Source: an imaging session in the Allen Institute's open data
# In a still and probably drowsy mouse, a few PV interneurons surge together across four visual areas

This mouse was meant to watch moving dots. For a third of the session she sat motionless, with a small pupil and often half-lowered eyelids, and probably dozed. During those spells, nine of 39 parvalbumin (PV) interneurons produced large, repeated surges of activity. They brightened together for about five seconds at a time in four visual areas, even when the screen was black. Their activity collapsed when the pupil dilated sharply or the mouse stirred.

These nine hardly responded to the dots, while PV cells beside them followed the dots trial after trial. Within one genetically labelled class of inhibitory neuron, some cells mainly reported the screen and others mainly reported the state of the brain.

## The system and the experiment

PV interneurons are the fast-spiking inhibitory cells of the cortex. Most are basket cells, which contact the cell bodies of pyramidal neurons and control when and how strongly those neurons fire. Each collects excitation from many neighbours, so PV cells are broadly tuned and are often treated as a gauge of local activity. The pooling is not blind, however. A PV cell most strongly inhibits the pyramidal cells that strongly excite it and share its visual preferences (Znamenskiy et al., 2024, Neuron). Neighbouring PV cells can thus serve different ensembles.

In this Allen Institute OpenScope session, a five-month-old female mouse expressed the calcium indicator GCaMP6s in PV cells. She was head-fixed on a running disc and had no task. For 69 minutes, two planes in each of four areas were imaged about 11 times a second, 131 to 269 µm deep, roughly in layer 2/3. Labelling was sparse. Counting each neuron once, there were 4 cells in primary visual cortex (V1), 8 in the posteromedial area (PM), 16 in the lateromedial area (LM) and 11 in the rostrolateral area (RL). Activity is given as ΔF/F, the percentage change in fluorescence, which follows firing slowly and does not resolve spikes.

Small grating patches first mapped receptive fields, which 37 of the 39 cells had. About two minutes each of drifting gratings, a blank screen and a black screen followed. Then came 2,024 one-second trials of moving dots, half a second apart. The dots filled a wide field, a small central patch, or both with different directions. Either all, 60% or none of them moved coherently, in one of eight directions. Most receptive fields lay away from the patch, so "dot response" below means the extra activity on wide-field trials over patch-only trials. The wide field also brightened the screen, so this response may reflect light as well as motion.

The mouse ran early on, was mostly quiet from minute 7 to minute 46, and was then active to the end. "Long stillness" means more than 10 seconds since the wheel last moved, and it totalled 24 minutes. "Alert" means within 5 seconds of a movement, but not running. During the dots, the pupil in long stillness had 42% of its running width. The eyelid gap was 60% of its running value, though it was just as narrow in the alert spells in between. Head-fixed mice often fall asleep during imaging and can do so with open eyes (Turner et al., 2020, eLife). Without an EEG, quiet waking, drowsiness and sleep cannot be told apart here.

## 1. Stillness brings surges that span four areas

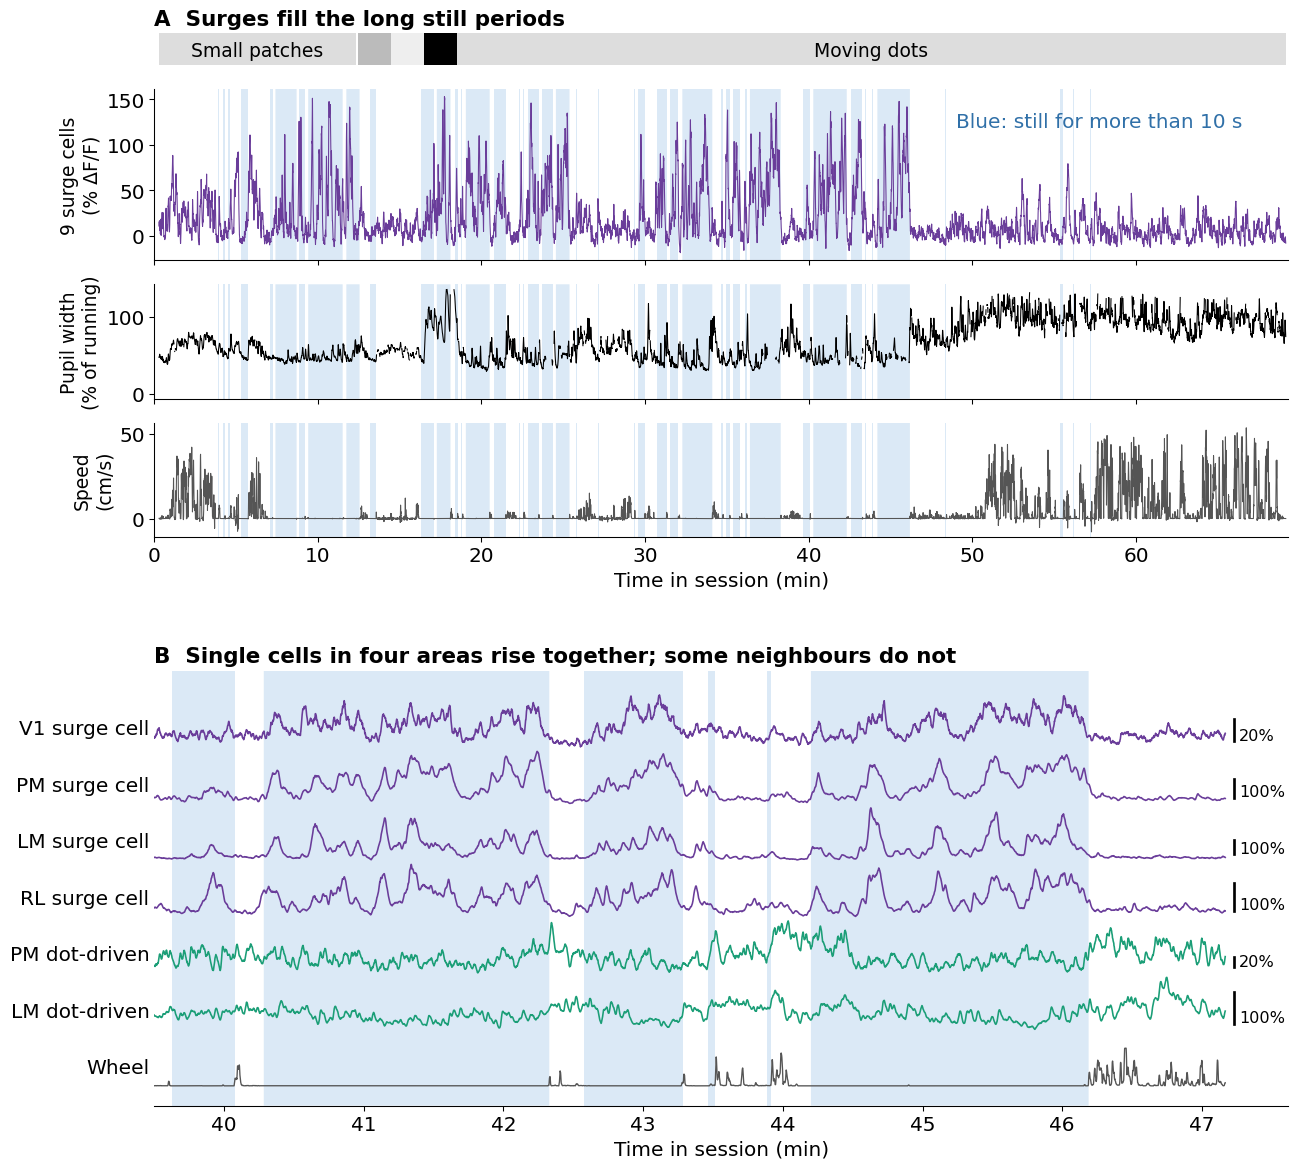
Panel A shows the whole session. The three short blocks in the top bar are the gratings, the blank screen and the black screen. Panel B shows six cells through the last long quiet spell.

The nine "surge cells" are those whose activity in long stillness correlated above 0.75 with the shared signal in the other areas. Four lay in PM, three in LM, one in RL and a faint one in V1. Their average rose above 70% ΔF/F on 75 occasions. Of these surges, 68 came in long stillness, where chance would have placed 25. The rate was 2.8 per minute in long stillness and 0.16 per minute at other times.

A typical surge peaked at 104% ΔF/F and lasted 5 seconds at half height. Within a still spell, surges came irregularly, a median of 12 seconds apart. Each of the nine cells joined at least 79% of them. No area clearly led: the fast fluctuations within surges lined up between areas to within one imaging frame, about 0.1 second.

The surges did not need a stimulus. Six occurred during the two minutes of black screen, when darkness had opened the pupil wide. The same nine cells were already tightly coupled before the dots began, each with a correlation above 0.7. Nor do the surges look like an optical artefact. During them the cell bodies brightened 2.3- to 4-fold after the surrounding glow was removed, while an inert bright speck changed by 6% and some cells in the same planes did not change at all.

Other work has found that PV activity in sensorimotor cortex climbs during episodes of slow-wave sleep (Niethard et al., 2021, Journal of Neuroscience). Putative PV basket cells in V1 are also especially active when a stationary mouse's cortex falls into slow, synchronized oscillations (Bugeon et al., 2022, Nature). Each surge may be the calcium envelope of one bout of such activity, although abnormal synchrony in this transgenic mouse cannot be excluded. Near-simultaneous timing in PM and LM, which lie on opposite sides of V1, would fit a common driver such as the thalamus. Spread through the cortex could also be too fast for the imaging to resolve.

## 2. The cells that surge most barely follow the dots

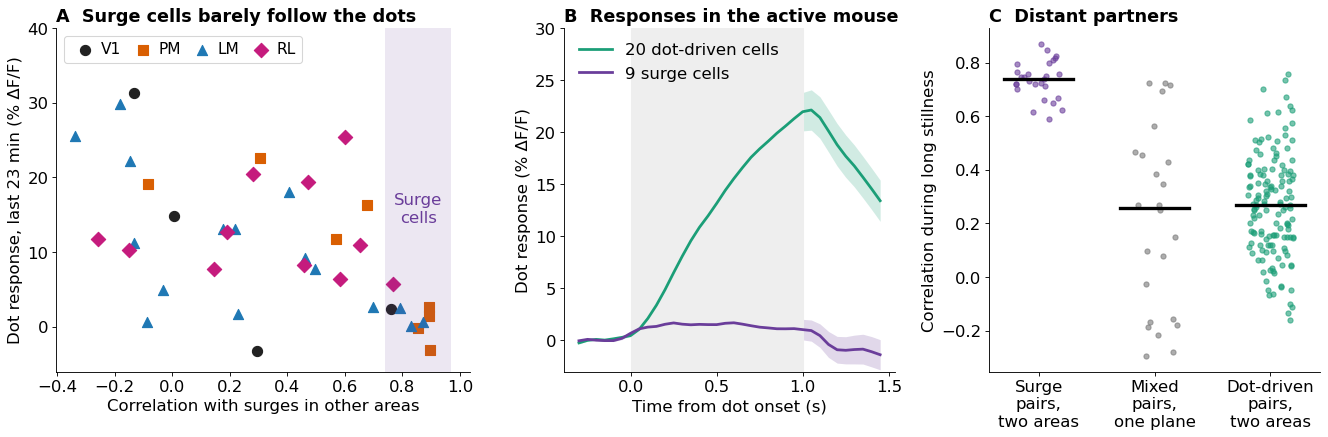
In the final 23 minutes the mouse was active and the surges had all but stopped, which gave an independent test of each cell's vision. Twenty cells, here called "dot-driven", had dot responses above 10% ΔF/F, with a median of 17%. None was a surge cell. The surge cells' median was 1.5% and their best was 5.7% (panels A and B). Several had dimmed by then, probably as the focus drifted, but they responded no better in the earlier still spells. Across all 39 cells, stronger coupling to the surges went with weaker dot responses (rank correlation −0.57). The relation held within PM and within LM, though not within RL.

The division cut across anatomy. In long stillness, two surge cells in different areas had a median correlation of 0.74, which is high partly by definition. A surge cell and a dot-driven cell in the same plane reached only 0.26 (panel C), or about 0.5 before the dots began to drive them apart. Proximity counted for something, but not much: over all pairs, cells in one plane correlated at 0.38 and cells in different areas at 0.28. Coupling was unrelated to how brightly a cell was labelled.

The two groups are best seen as parts of a continuum. Four dot-driven cells joined the surges substantially, with correlations above 0.5. Among the 30 cells outside the surge group, the trade-off was weak and not significant (−0.24). Surge cells were not blind either. At least six of the nine had a receptive field, although their responses to the mapping patches were less than half those of dot-driven cells. Some other stimulus might drive them well.

One explanation is that the groups pool different pyramidal ensembles, one dominated by visual input and the other by internally generated activity. Another is that they are molecular subtypes. Bugeon and colleagues found that putative basket and chandelier cells, both PV types, have opposite relations to brain state. They found no significant difference in visual responses between such types, however, so subtype alone may not explain the pattern here.

## 3. A brief arousal suppresses the surges for about ten seconds

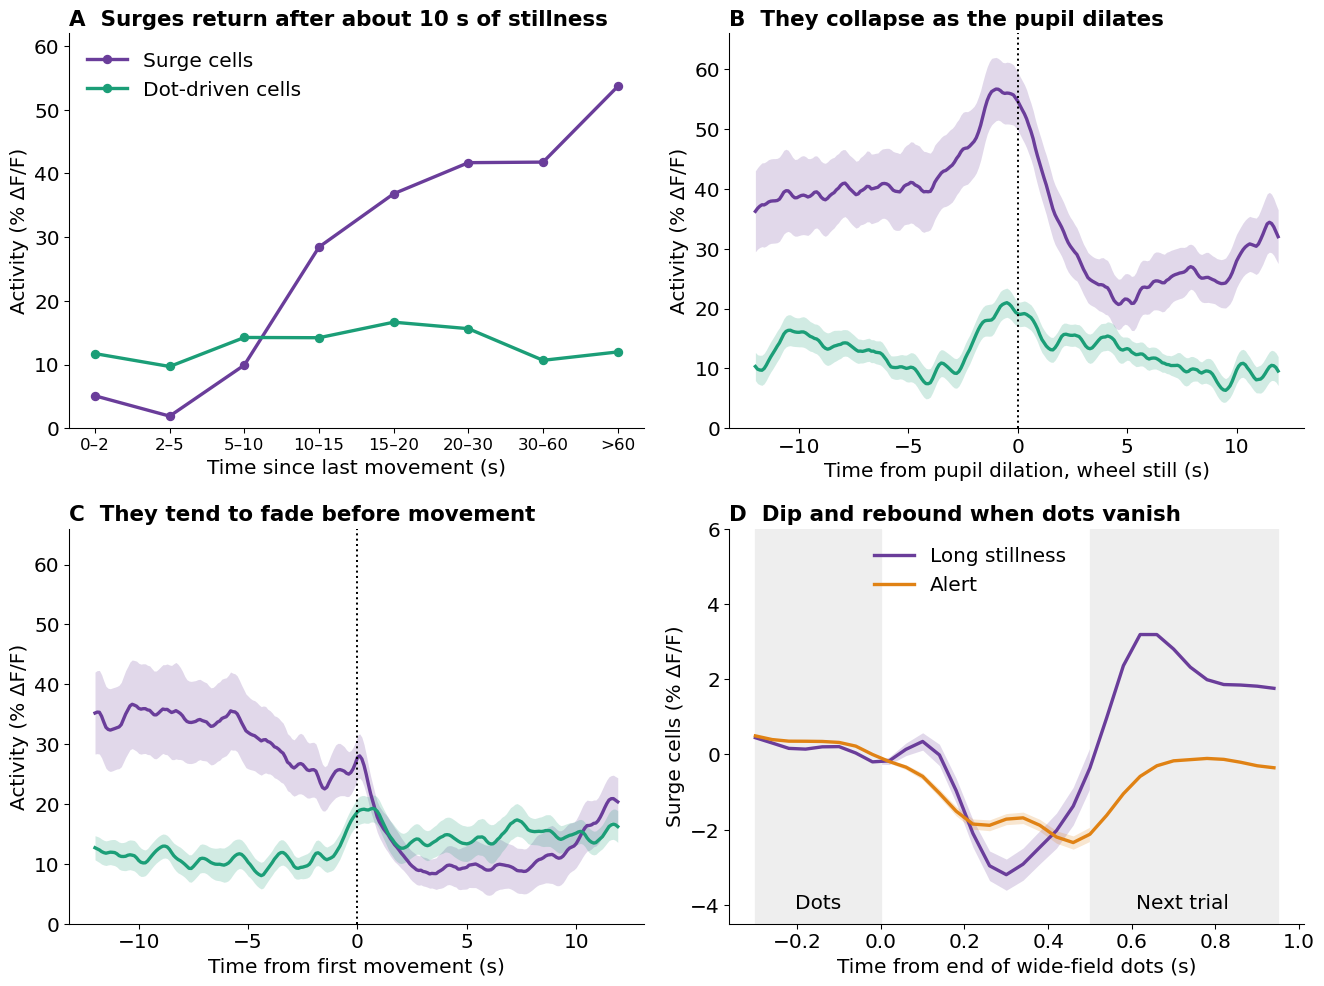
Surge cells recovered slowly after any movement (panel A; bands in the other panels are standard errors). They averaged 2% ΔF/F at 2 to 5 seconds after the wheel stopped, 28% at 10 to 15 seconds, and 54% after a minute. Dot-driven cells, as a group, stayed between 10% and 17% throughout.

Locomotion was not needed to end a surge. On 33 occasions the pupil dilated sharply, typically by half its width, while the wheel stayed still. Surge-cell activity fell from 52% just before the dilation to 23% three to six seconds after it (panel B). At other still moments that began from the same level, it stayed at 47%. Activity fell in 26 of the 33 cases and remained low for roughly ten seconds. The apparent climb just before the dilation was not consistent from one event to the next.

About 60% of sharp dilations coincided with the dimmer patch-only trials, so the pupil's light reflex contributed to them. It does not explain the fall. A patch-only trial typically widened the pupil by a fifth without lowering surge-cell activity, and activity still roughly halved after dilations that the dimming could not account for.

There was a hint that the change of state precedes action. Before 33 movements that broke a long rest, surge-cell activity slipped from 35% to 25% by one to three seconds ahead of the first wheel motion (panel C). At comparable moments with no movement to follow, it was 41%. Only about half of the movements showed a decline, so this is a tendency and a poor predictor of any single movement.

Pupil dilation is known to accompany the release of noradrenaline and acetylcholine in cortex, which breaks up slow synchronized activity. The ten-second pause plausibly reflects the time those signals take to wear off. Neither transmitter was measured here.

## 4. Surge cells are quietest between drowsiness and running

Running usually excites PV cells in visual cortex (Pakan et al., 2016, eLife), and it did here. Late in the session, 28 of the 39 cells were more active during running than during pauses, and 3 were less active. Yet 21 cells were also more active in long stillness than in the alert spells interleaved with it, while 8 were less active.

Surge cells showed both effects. During the dots they averaged 47% ΔF/F in long stillness, 4% when alert and 13% when running. In the first 12 minutes, during the mapping patches, running drove them as strongly as stillness did: 36% against 32%, with 11% when alert. Eight of the nine were significantly excited by running, three reached their highest peak of the session during it, and it accounted for five of the 75 surges.

Their relation to arousal is therefore U-shaped, probably because two different inputs reach them: synchronized activity at the drowsy end and movement-related excitation at the other. The same cell could be called "excited by running" or "suppressed by running" depending on how sleepy the mouse was during the rest periods used for comparison.

## 5. In stillness, the end of a stimulus sets off a dip and rebound

Although the dots gave surge cells little sustained drive, their disappearance left a mark (panel D above). In long stillness, activity dipped by 3% ΔF/F at 0.3 seconds after wide-field dots vanished. All nine cells dipped relative to patch-only trials. In the alert mouse the dip was about half as deep.

In stillness the rebound began before the next trial, and its size depended mostly on the stimulus that had just ended. After wide-field dots, the upswing was 5.5% if wide-field dots came next and 4.8% if only the small patch did. After a patch-only trial, the onset of wide-field dots produced just 2.1%. The rebound peaked 3% above the starting level at about 0.6 seconds. That overshoot may belong to the next trial, because activity stood just as high at that moment after patch-only trials, which caused no dip.

A pause followed by a rebound is how thalamus and cortex typically answer an abrupt input at low arousal. Hyperpolarized thalamic neurons fire bursts as inhibition lifts. That mechanism is a conjecture here, since a simple resumption of ongoing firing would fit as well. The swing is also tiny beside a spontaneous surge.

## 6. Vision continues in stillness, at two-thirds of its strength

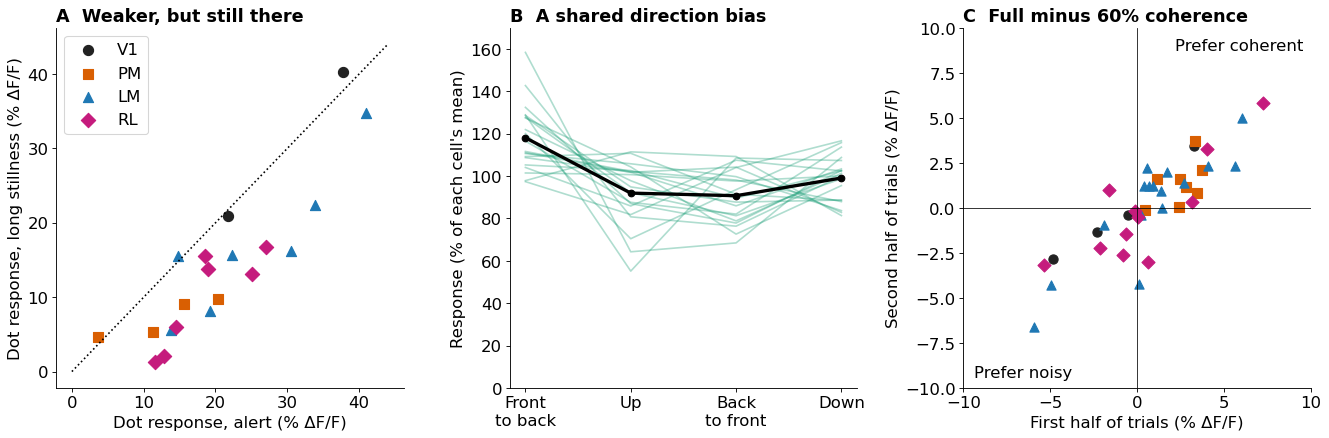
The dot-driven cells kept responding while the mouse was still. Their mean response fell from 21% ΔF/F in alert spells to 14% in the long stillness between them (panel A). That is 67% of the alert value, with a 95% interval of 53 to 80%, and 17 of the 20 cells declined. The population still identified which of four directions was shown on 50% of held-out trials, against 62% when alert and 25% by chance.

The loss was uneven. LM cells kept 67% of their response, PM cells 56% and RL cells 53%. The two dot-driven V1 cells kept all of theirs. This suggests that the signal reaches V1 intact and weakens on its way onward, but two cells are thin evidence.

Responses were smaller during surges (11%) than between them (17%). It is tempting to conclude that surge cells inhibit the visual pathway, and this session does not show that. Strong surges and a small pupil both went with weaker responses, and neither was consistently the better predictor. A smaller pupil also admits less light. Surges and weak responses may simply be two consequences of low arousal.

## 7. Dot-driven cells share a direction bias but disagree about coherence

As expected of PV cells, tuning was broad. Among the four horizontal and vertical directions, which made up most trials, a dot-driven cell's worst typically evoked 70% of its best response. The small preferences were nonetheless aligned. Of these four, 16 of the 20 cells responded most to the same horizontal direction, which by the usual screen convention is front to back (panel B). On average it evoked 24% more than the opposite direction. The two diagonals on either side of it were just as effective, so the bias covers a wide fan of backward motion.

Front-to-back motion is what a mouse sees when it moves forward. The bias was as clear in long stillness as in running, so it does not depend on actual locomotion. VIP interneurons in V1 favour the same direction at low contrast (Millman et al., 2020, eLife). A cell that pools many inputs should average away their individual preferences and keep whatever bias they share, which is probably what these PV cells reveal.

Coherence made almost no difference to the group mean: 18% ΔF/F for incoherent dots and 17% for both 60% and full coherence. That flat average hid opposing preferences. Of all 39 cells, 12 responded significantly more to full than to 60% coherence, and 8 significantly less. The differences were only a few percent ΔF/F, but they held across directions and repeated between the two halves of the trials (correlation 0.85, panel C). Noisy dots contain many directions at once and may best drive PV cells that pool widely. Coherent dots may favour those fed by neurons that integrate motion over space.

Two results were negative. No cell's response depended detectably on the angle between patch and surround motion. This was a weak test, because 32 of the 39 receptive fields peaked at least 20° from the screen centre. The block of drifting gratings also produced no sustained trial-by-trial rise in any cell, although small patches of the same grating did drive them. Surround suppression could explain that, but there were only 80 closely spaced trials.

## What this session adds

In this one mouse, upper-layer PV cells did not form a single pool of inhibition. About half followed the visual stimulus, with broad tuning and a gain that depended on arousal. About a quarter barely followed it, and instead joined a signal shared across areas that emerged after ten seconds of stillness and collapsed at the next arousal. These fractions come from a small, sparsely labelled sample, and no pyramidal cells were recorded. Whether surge cells restrain the synchronized activity of the drowsy cortex, help to time it or merely follow it remains open.

